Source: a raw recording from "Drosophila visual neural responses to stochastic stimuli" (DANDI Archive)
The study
The authors image neurons of the motion-detection circuit in the optic lobe of living fruit flies while the flies view visual stimuli. They alter ion channel expression in single cell types to ask how the timing of excitatory and inhibitory inputs bears on the speed tuning of the direction-selective cells T4 and T5. Tm3 is one of the excitatory inputs to T4.

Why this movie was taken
It is one of many recordings of Tm3 axons, here from a female Drosophila melanogaster with no manipulation listed (control); other flies carry RNAi against the potassium channel slowpoke in Tm3. One two-photon panel (930 nm excitation) shows GCaMP6f, brighter when calcium rises. The clip is an excerpt, raw frames 3917-4696 of 11369, 4 averaged per frame: 195 frames, about 0.31 s apart, 0 to 59.69 s, taking the stated 13 Hz as correct (the series header says 3 Hz). Contrast is fixed, with 1 px smoothing and no bleaching correction. The frames appear already motion-corrected, so black margins or jumps may appear. What stimulus was shown, and when, is not stored; horizontal stripes or uniform flicker are probably stray stimulus light. Scale is not recorded; the picture may be rotated or mirrored. The clip was not chosen for its content and may be uneventful.

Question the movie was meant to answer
Does calcium in the Tm3 axons of a control fly change over time during a session with visual stimuli, and if so where and how fast?

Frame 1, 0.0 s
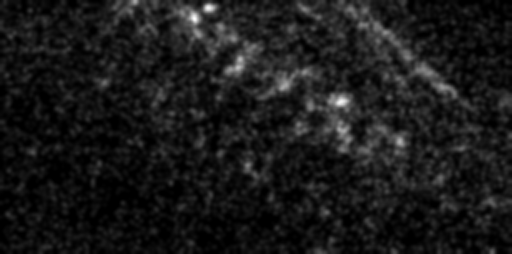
Tm3 neurons carry brightness-increment (ON) signals through the fly's medulla, the second optic neuropil. From other work, each Tm3 receives input largely from the lamina cell L1 in the outer medulla, often from more than one column, and sends its axon inward, giving putatively cholinergic excitation to T4 dendrites in layer M10 (PMC5435463) before continuing to the lobula. T4 compares this fast excitation with differently timed inputs, including delayed inhibition, to compute motion direction. Depolarization opens voltage-gated calcium channels in Tm3 terminals, so GCaMP6f brightness serves as a slower, smoothed proxy for presynaptic drive. Slowpoke, a calcium-activated potassium channel, would normally help repolarize the membrane; this control fly has no listed manipulation, so it shows the baseline dynamics. The recording asks whether terminal calcium changes during visual stimulation, where, and how fast.

At this moment the Tm3 arbors show a row of patchy varicosities along an oblique band, probably terminals in one inner medulla layer; Tm3 processes there do not line up with single columns (PMC5435463), so a varicosity need not stand for one column. A thin, straighter strand runs roughly parallel to the band; it is probably a bundle of Tm3 axons leaving for the lobula. Most of the band is dim, compatible with low calcium, but one frame cannot separate active terminals from those with more indicator.

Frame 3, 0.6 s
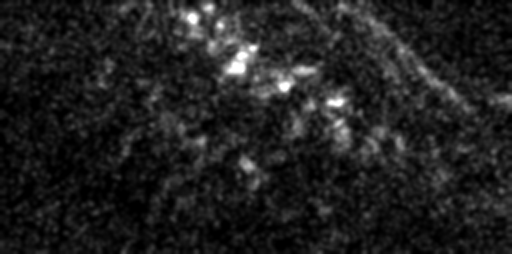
Calcium very likely rises in several neighbouring Tm3 terminals at once. The varicosities change little over the first 0.3 s, then brighten sharply within one averaged frame. The gain is strongest in one cluster toward the upper end of the band, which roughly doubles, and is clear in the next cluster along, while terminals at the lower end stay close to their earlier level. A separate, fainter spot on the side of the band away from the strand also brightens, probably Tm3 varicosities in a more distal medulla layer, since the axon bundle on the opposite side probably marks the way out to the lobula. The parallel strand gains only a fifth or so, which argues against stray stimulus light or a general gain in brightness.

A likely cause is an ON signal reaching these cells through L1, depolarizing the terminals and opening their calcium channels; because neighbouring terminals view neighbouring points in space, a patchy rise would suit a local or moving stimulus. That remains a guess, since stimulus timing is unknown; a decay over the next second or so would strengthen the calcium reading.

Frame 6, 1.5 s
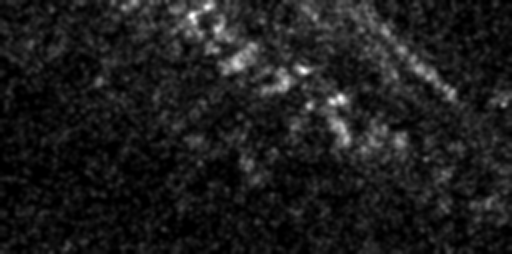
The calcium rise is subsiding, as expected if the ON drive to these Tm3 terminals was brief. The strongest cluster, toward the upper end of the band, falls steadily from its peak at 0.6 s and has lost about three quarters of its gain by 1.5 s. The next cluster and the fainter spot across the band decline over the same second. The bright mid-band varicosity reaches its own smaller peak one frame later, at 0.9 s, before falling back, perhaps because its drive came slightly later. Terminals at the lower end hold their level and the parallel strand persists, so a uniform loss of light or bleaching does not explain the local decay. This strengthens the calcium reading.

Underneath, the terminals probably repolarize, their calcium channels close, and pumps and buffers clear calcium. Slowpoke could help the repolarization, but one control recording cannot show that. The decay over several tenths of a second also includes GCaMP6f's own unbinding, so the voltage response was probably shorter.

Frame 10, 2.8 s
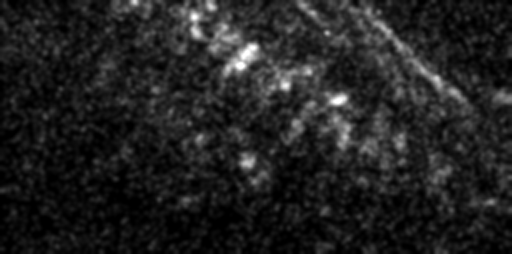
Calcium rises again in the Tm3 terminals that responded first. The cluster toward the upper end of the band is back near its starting level by 2.2 s, then brightens abruptly by 2.5 s and peaks at 2.8 s, about 1.9 s after the first rise and nearly as high. The fainter spot across the band peaks with it, at least as high as before. The next cluster along gains about half as much or less, the mid-band varicosity recovers from a dip at 2.2 s, and the lowest terminals gain little.

A second brief depolarization, perhaps from another ON event seen by these cells, would reopen calcium channels after the first load had mostly been cleared. Two events do not establish a rhythm or link to the stimulus.

The parallel strand brightens too, by a third or more. If it is a bundle of Tm3 axons it may carry some of the same calcium, though a small brightness change shared by the whole field could contribute; the much larger and uneven gain in the terminals still favours local calcium entry.

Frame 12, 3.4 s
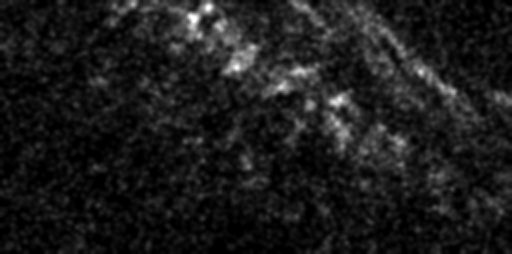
Calcium is falling again in the Tm3 terminals that rose last. The cluster toward the upper end of the band loses more than half its gain over these 0.6 s and the fainter spot across the band loses most of its gain, the larger part by 3.1 s. This resembles the decay after the first rise, as expected if depolarization was brief and extrusion and buffering then took over, with GCaMP6f unbinding stretching the visible tail.

The decline is not complete: the upper cluster remains above its level at the start, and the next cluster along keeps its overall level, perhaps because weaker ON drive continues. The terminals at the top edge do not change clearly, and the lowest terminals stay low.

The parallel strand also gives back part of its gain, so it followed this second event in a reduced form, as axons carrying the same signal might.

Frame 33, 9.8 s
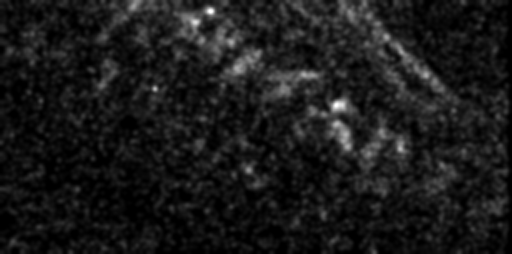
Calcium in the Tm3 terminals stays somewhat raised until about 5.5 s, then drops to its lowest level so far and remains flat. In the upper cluster a smaller rise near 4.0-4.9 s keeps the level 30-50% above rest; the fainter spot and the strand stay raised as well. All of these fall together by 5.8 s, and from 6 to 9.8 s no rise follows. The whole active phase since 0.6 s therefore lasted about 5 s.

A shared end suits ON drive that stopped for all these cells at once, after which clearance returned the terminals to rest within a few tenths of a second. During the quiet stretch the spots still flicker, but each varies independently from frame to frame as expected from few photons, so these small changes should not be read as calcium in single terminals. The mid-band varicosity remains the brightest point even at rest, from higher resting calcium, more indicator or both.

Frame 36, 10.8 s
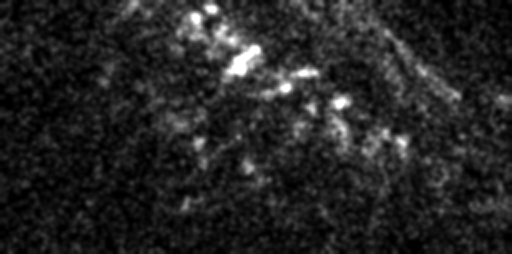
Calcium rises along the Tm3 band in sequence, lower end first. At 10.5 s the lowest terminals brighten by 75-90% while the upper cluster has barely begun; one frame later, at 10.8 s, the upper cluster jumps to more than twice its resting level, the next cluster along doubles, and the lowest terminals are already slipping back. The top edge gains moderately and the mid-band varicosity slightly. This new activity begins about 9.9 s after the first rise and ends a quiet stretch of some 5 s.

An ON edge or bar moving across the visual field could recruit neighbouring Tm3 cells in turn through L1, giving this spread within about 0.3 s; differences in response delay between cells are the alternative. The lowest terminals can therefore respond, even though they gained little at 0.6 and 2.5 s.

The parallel strand is unchanged at 10.5 s and gains little at 10.8 s, which rules against a general gain in brightness. Fainter spots and thin processes away from the strand also brighten at 10.8 s, probably the incoming columnar part of Tm3 axons carrying the same depolarization.

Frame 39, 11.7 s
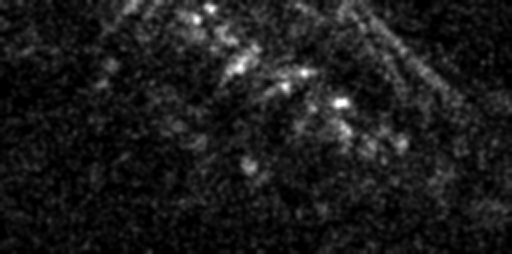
Calcium in the upper Tm3 terminals stays high for about 0.6 s, then falls across the whole band. The strongest cluster is equally bright at 10.8 and 11.1 s, is somewhat lower by 11.4 s and loses most of its gain by 11.7 s; its brightest points are clipped at the fixed contrast, so some earlier change could be hidden. The next cluster and top edge follow the same course. The mid-band varicosity peaks at 11.1 s and is almost back to rest by 11.7 s. The lowest terminals, which rose first, decline steadily from 10.5 s and are at rest by the end, so the response also ends first where it began.

Maintained ON drive, or slow indicator unbinding after a brief depolarization, could give the plateau; the later drop probably reflects channel closure and calcium clearance overtaking entry.

Thin processes on the side away from the strand brighten about threefold at 10.8-11.1 s and fade by 11.7 s, so calcium probably rises along Tm3 axons as well as in their varicosities. The parallel strand gains briefly at 11.1 s and falls back with the terminals, which would suit axons sharing a weaker signal.

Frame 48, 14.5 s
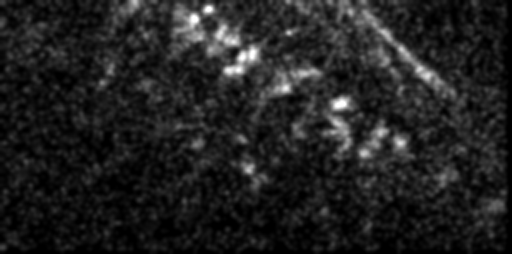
Calcium in the upper Tm3 cluster finishes its decline by about 12.6 s, then rises again from 13.2 s. It reaches about half the gain seen at 10.8 s by 13.5 s and, after a partial dip, again at 14.5 s, with the neighbouring terminals toward the top edge doing the same. Renewed ON drive would reopen calcium channels before the active phase has ended.

The rise spreads along the band. The lowest terminals brighten by about two thirds at 14.2 s, while the next cluster along is still low; that cluster gains only at 14.5 s. Different Tm3 cells are therefore probably driven at different moments, as a spatially structured or moving stimulus would do. The bright mid-band varicosity lags, with only a modest gain by the end.

The parallel strand rises by about a quarter during this time and by half at 14.5 s. Part of that last step may be a brightness change shared across the field, but the unequal timing of the terminals points to calcium.

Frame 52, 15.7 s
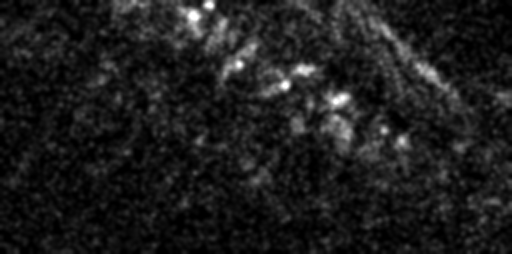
Calcium in the upper Tm3 cluster steps down by half at 14.8 s, holds a moderate level to 15.4 s and is close to rest by 15.7 s, as expected if ON drive was ending and clearance overtook entry. The other terminals do not fall in step. The next cluster along, the mid-band varicosity and the top edge remain 30-60% above rest through 15.7 s, and the lowest terminals stay raised to 15.4 s before dropping. Separate cells probably lose their drive at slightly different moments.

The fainter spot across the band stays raised to 15.1 s and then fades, in keeping with the terminals. The active phase that began at 10.5 s has now lasted about 5 s, much like the first one. Single bright points that come and go in the clusters are no larger than photon noise and say nothing about calcium.

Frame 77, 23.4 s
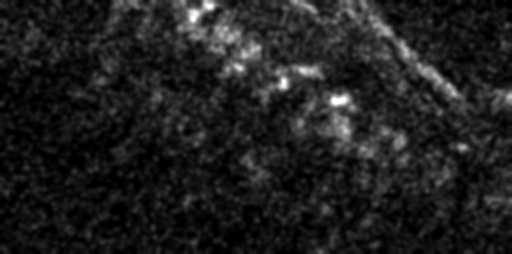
Calcium in the Tm3 terminals rests near its low level from about 16.3 to 20.6 s, then rises again across the upper and middle band at 20.9 s. The top edge, the upper cluster and the next cluster along build up over two to three frames to 21.2-21.5 s; the next cluster and the top edge gain about as much as at 10.8 s, the upper cluster about half as much. The mid-band varicosity and the fainter spots across the band rise too, while the lowest terminals barely change. The next cluster is back at rest at 22.2 s and rises a second time by 22.8-23.1 s, when the mid-band varicosity reaches its own peak, so drive arrives more than once.

This is the third active phase, starting about 10.4 s after the second, which itself started 9.9 s after the first. Recurrence at nearly equal intervals suits visual stimuli presented on a fixed schedule with pauses, though stimulus times are unknown and an internal rhythm is not excluded. The parallel strand gains about a third, less than the responding terminals, perhaps as axons carrying a weaker signal.

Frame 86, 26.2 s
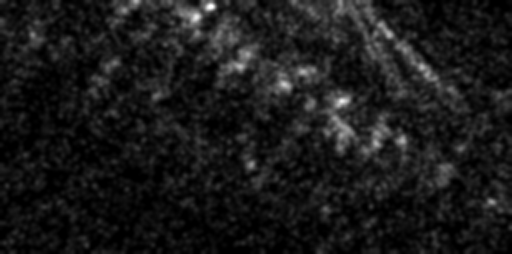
The third active phase ends: calcium in the Tm3 terminals declines from its raised level at 23.4 s to rest by about 25.5 s. The next cluster along falls first, losing most of its gain by 24.3 s; the upper cluster and the top edge hold 25-45% above rest until 24.3 s and then fall. The mid-band varicosity also returns to rest. The lowest terminals had little to lose and hardly change.

This fits ON drive ending while clearance removes the accumulated calcium, with the staggered times reflecting when each cell was last driven. The phase lasted about 4-5 s, similar to the two before it. The parallel strand stays raised to 24.3 s and then settles with the terminals, rather than persisting unchanged, as a bundle of Tm3 axons sharing the signal might do. A small isolated gain in the upper cluster at 25.2 s is only just above the frame-to-frame noise.

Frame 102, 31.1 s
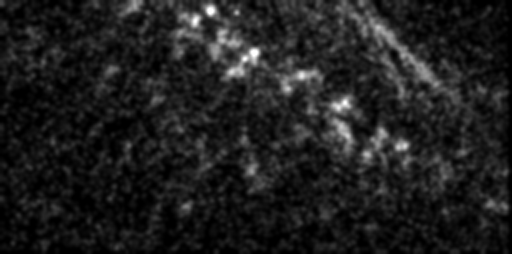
Calcium in the Tm3 terminals rests at its low level for about 4 s and then rises together at 30.8-31.1 s. The upper cluster and its neighbour toward the top edge gain 45-65% over two frames, the fainter spot across the band gains about as much, and the next cluster joins at 31.1 s. The lowest terminals gain about 25%, and the mid-band varicosity slightly.

This is the start of a fourth active phase, about 9.9 s after the third. The regular return again suits ON drive arriving on a fixed schedule, probably from repeated visual stimuli, and depolarization of many Tm3 cells at once would open their calcium channels together. The parallel strand rises by a fifth to a third at the same time, less than the main terminals, so a field-wide brightness change can account for only a small part.

Before this, the spots only flicker: the bright mid-band varicosity varies no more than expected from photon noise, so no separate entry in single terminals can be claimed.

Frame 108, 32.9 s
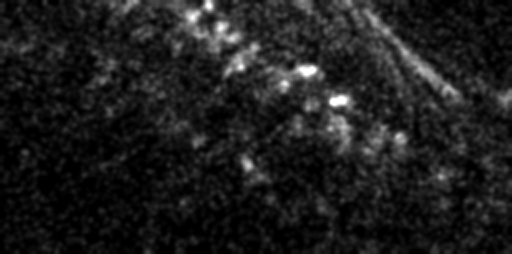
Calcium builds up further in the Tm3 terminals, most strongly in the next cluster along. After a brief dip in most terminals at 31.4 s, that cluster climbs over about 1.2 s, from 31.7 to 32.9 s, to roughly twice its resting level, as high as at 10.8 s. The mid-band varicosity gains about half from 32.0 s, the terminals near the top edge and the fainter spot gain 65-80%, and the lowest terminals rise by 40-55% for a frame or two between 32.0 and 32.6 s. The upper cluster, by contrast, stays at a moderate level and ends lower.

The dominant terminal has thus changed since 10.8 s, when the upper cluster led. ON drive concentrated on different cells would do this, with repeated or continuing input keeping calcium entry ahead of clearance and producing a slow climb instead of a single jump. The parallel strand rises by 40-55%, perhaps as axons sharing the drive, so this phase involves much of the recorded population and not just two varicosities.

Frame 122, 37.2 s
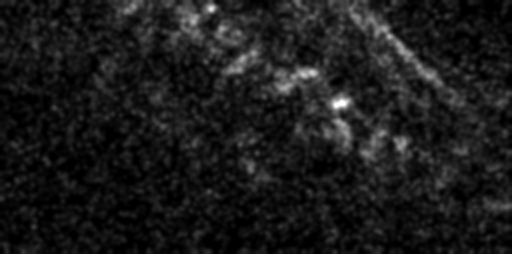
Calcium remains high in the Tm3 terminals until about 34.8 s, then falls in nearly all of them by 35.1 s. The next cluster along declines slowly from its peak at 32.9 s, while the upper cluster does the opposite: it is low from 32.9 to 34.2 s and then jumps to 75-79% above rest at 34.5-34.8 s, its strongest level of this active phase. Neighbouring terminals are therefore driven at different moments within one phase, as expected if the stimulus varies across the visual field.

The shared drop at 35.1 s, about 4.3 s after this phase began, suits ON drive ending for all these cells, followed by clearance. The mid-band varicosity and top edge return to rest. The next cluster alone keeps a tail of roughly 25-50% to 37.2 s, perhaps slower clearance after its larger calcium load or weak continued drive. The parallel strand fades gradually over the same 2 s.

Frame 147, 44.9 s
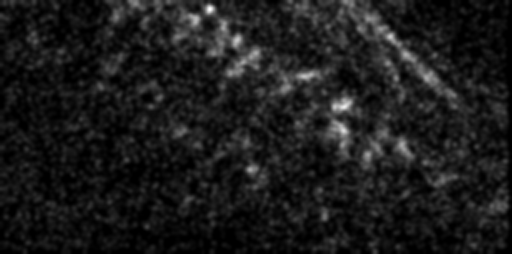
Calcium in the Tm3 terminals rests at a low level until 40.3 s, then rises abruptly at 40.6-40.9 s. The upper cluster, the next cluster along and the terminals toward the top edge all gain 70-90% by 40.9 s, and the mid-band varicosity about half; the lowest terminals barely change. The rise needs two frames and is smaller than at 10.8 s in the upper cluster, but comes close to it in the next cluster.

The level is held for a little over a second. At 42.2 s the next cluster and mid-band varicosity fall back within about one frame while the upper cluster stays raised; it then shows separate gains near 42.8, 43.7 and 44.3 s without them. ON drive probably persists on some cells after leaving others.

This fifth active phase starts about 9.8 s after the fourth, continuing the regular cycle. The parallel strand is almost unchanged at 40.6 s and gains at most a third later, so the onset is not a general brightening.

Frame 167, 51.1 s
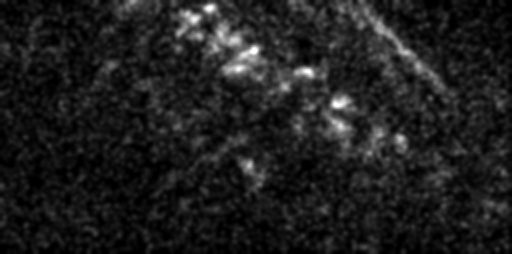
The fifth active phase ends with one more shared rise and a sixth begins on time. At 45.2 s the upper cluster, the next cluster along and the fainter spot across the band gain 65-80% together, the mid-band varicosity somewhat, and by 45.8 s they are back near rest. The phase since 40.6 s thus lasted about 5 s. The quick return suits a brief final ON drive followed by clearance.

From 46 to 50.5 s calcium stays low, with only photon-level flicker, apart from a slightly raised next cluster. At 50.8 s the upper cluster and the terminals toward the top edge jump by 65-75%, reaching 80-95% by 51.1 s, when the next cluster and the fainter spot join. The mid-band varicosity and lowest terminals gain little. ON drive has probably returned to the upper cells first, about 10.2 s after the previous onset. The parallel strand gains no more than a fifth, so a general brightening does not explain it.

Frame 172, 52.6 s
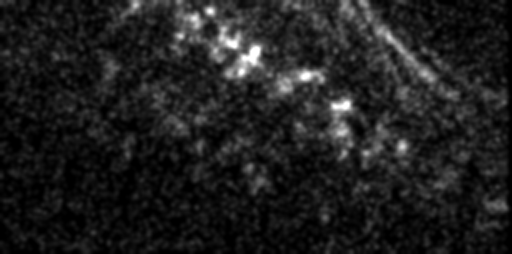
Calcium in the upper Tm3 cluster stays high over this interval. It peaks at 51.4 s, drops by about half in one frame at 51.7 s, and is back almost to its peak by 52.6 s; the neighbouring terminals toward the top edge follow the same course. Repeated ON drive could reopen calcium channels before clearance finishes, giving closely spaced peaks.

The next cluster along remains only moderately raised until 52.3 s and the mid-band varicosity stays near rest; both then gain at 52.6 s. Drive thus reaches the upper terminals about 1.8 s before the mid-band ones, opposite to the order at 10.5 s, when the lower end of the band led. A moving or spatially varying stimulus could give either order. The lowest terminals change little.

The fainter spot across the band fades gradually over about 1.5 s, compatible with clearance. The parallel strand rises only slowly to about a third.

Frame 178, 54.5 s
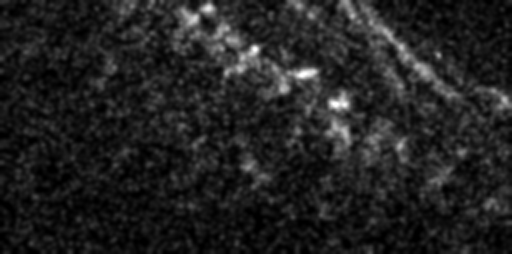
Calcium in the upper Tm3 cluster declines over about 0.9 s from 52.6 s, as expected if ON drive ended and clearance overtook entry, but does not reach rest: by 53.5-53.8 s it still holds about half above it. The next cluster along stays raised throughout, and the mid-band varicosity peaks at 52.9 s and then softens, so the terminals are at different points of their responses.

At 54.2 s a further brief rise is shared by the upper cluster, its neighbours, the next cluster and the fainter spot, and thin processes on the side away from the strand appear with it, probably the incoming Tm3 axons. By 54.5 s the upper cluster has lost nearly half its gain while the next cluster holds. A half-fall in about 0.3 s is within reach of GCaMP6f, whose decay after a brief burst in hippocampal dendrites has a half-time near that value (PMC5138832), so brief calcium entry is the simplest reading. The strand is also raised by 40-50% at 52.9 and 54.2 s, perhaps as axons sharing the signal. The lowest terminals show no lasting rise.

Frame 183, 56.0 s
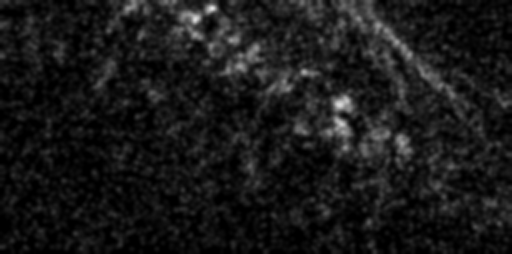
The sixth active phase ends: calcium returns to rest in all the Tm3 terminals within about a second. The upper cluster gains once more at 54.8 s and then falls by 55.4-55.7 s. The next cluster along declines stepwise from 54.5 s and is at rest by 55.4 s, the mid-band varicosity follows by 55.7 s, and the terminals at the top edge drop to rest by 55.4 s. The fainter spot across the band and the parallel strand settle over the same period. The terminals below the mid-band varicosity and at the lower end, which had hardly responded, stay near their low level.

A common end after about 4.5 s again suits ON drive stopping for the whole set of cells, with clearance and GCaMP6f unbinding setting the fall of several tenths of a second. Because the low terminals hold their level, general light loss or bleaching does not explain it.

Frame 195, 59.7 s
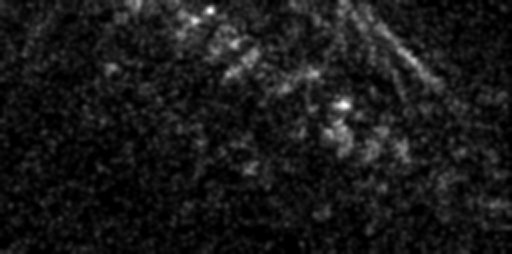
Calcium in the Tm3 terminals stays at rest to the end of the excerpt, with no shared rise, as in the earlier quiet stretches of about 5 s. The spots flicker and change outline, but each varies independently from frame to frame by about 5-15%, as photon noise would make them do, so no calcium entry can be claimed. The mid-band varicosity remains the brightest point even now.

Over the minute, calcium rose in six active phases of about 4-5 s, beginning near 0.6, 10.5, 20.9, 30.8, 40.6 and 50.8 s and separated by quiet stretches of 5-6 s. Within each phase the terminals brightened in several bursts, with the leading cluster changing from one to the next. Such a regular 10 s cycle very likely reflects repeated visual stimulation with pauses, because drive through L1 would then switch on and off for the whole set of cells. Stimulus times are not stored, so no single burst can be tied to a visual event.

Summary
Tm3 neurons carry ON signals, largely from L1, and in other work excite T4 dendrites. Depolarization opens calcium channels in Tm3 terminals, and GCaMP6f reports the resulting calcium with a lag. Here, a band of varicosities, probably Tm3 terminals in one inner medulla layer, stayed in place while calcium rose in six active phases of about 4-5 s, beginning near 0.6, 10.5, 20.9, 30.8, 40.6 and 50.8 s, with quiet stretches of 5-6 s between them. Each phase held several bursts lasting roughly a second. The strongest came at 10.8 s: the lowest terminals rose first, at 10.5 s, the upper cluster more than doubled one frame later, stayed high to 11.4 s and declined over about a second, probably as channels closed and clearance overtook entry. Other clusters led later, such as the next cluster along at 32.9 s. In quiet stretches the terminals only flickered, by amounts expected from photon noise.

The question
Yes. Calcium changes over time in these control Tm3 axons, most in the upper and next clusters and in the fainter varicosities across the band, less in the mid-band varicosity and least in the lowest terminals. The shared rises take one or two averaged frames (0.3-0.6 s) at most phases and over a second at 32-33 s; bursts decline over several tenths of a second to a second. The on-off cycle repeats every 10 s or so. True onset speed is hidden by averaging and GCaMP6f kinetics, the largest peaks are clipped, and all durations would lengthen about fourfold if the header's 3 Hz were right. The brightening is positive across the labelled structures and the parallel strand grows brighter without changing width, so a focus shift is not needed; a faint field-wide glow in the active phases is far too small to explain it. The regular cycle makes visual stimulation the likely cause, but without stimulus times no rise can be called evoked, and one control recording says nothing about slowpoke.

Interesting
1. The six active phases recur every 9.8-10.4 s. Stimulus presentations with pauses are the likely cause; an internal or behavioural rhythm is less likely, and excerpts from three other control flies lack this cycle, so it is not a fixed property of Tm3. Confidence in the cycle is high and in the cause moderate. Stimulus timestamps, or a recording in darkness, would decide.

2. At 10.5 s the lowest terminals led the upper ones by about 0.3 s, while at 50.8 s the upper terminals led the mid-band ones by 1.8 s. An ON feature moving across neighbouring receptive fields could produce either order; differing delays between cells could not easily reverse it. Confidence in the order is good, in the cause low. Mapping each terminal's receptive field and moving an edge both ways would test this.

3. Thin processes on the distal side and, more weakly, the parallel strand brightened in the active phases. Calcium may rise along Tm3 axons as well as in their varicosities, or out-of-focus light from active terminals may spill onto them. Confidence is moderate. Sparse labelling of single Tm3 cells with a calcium-insensitive fluorophore would distinguish these.

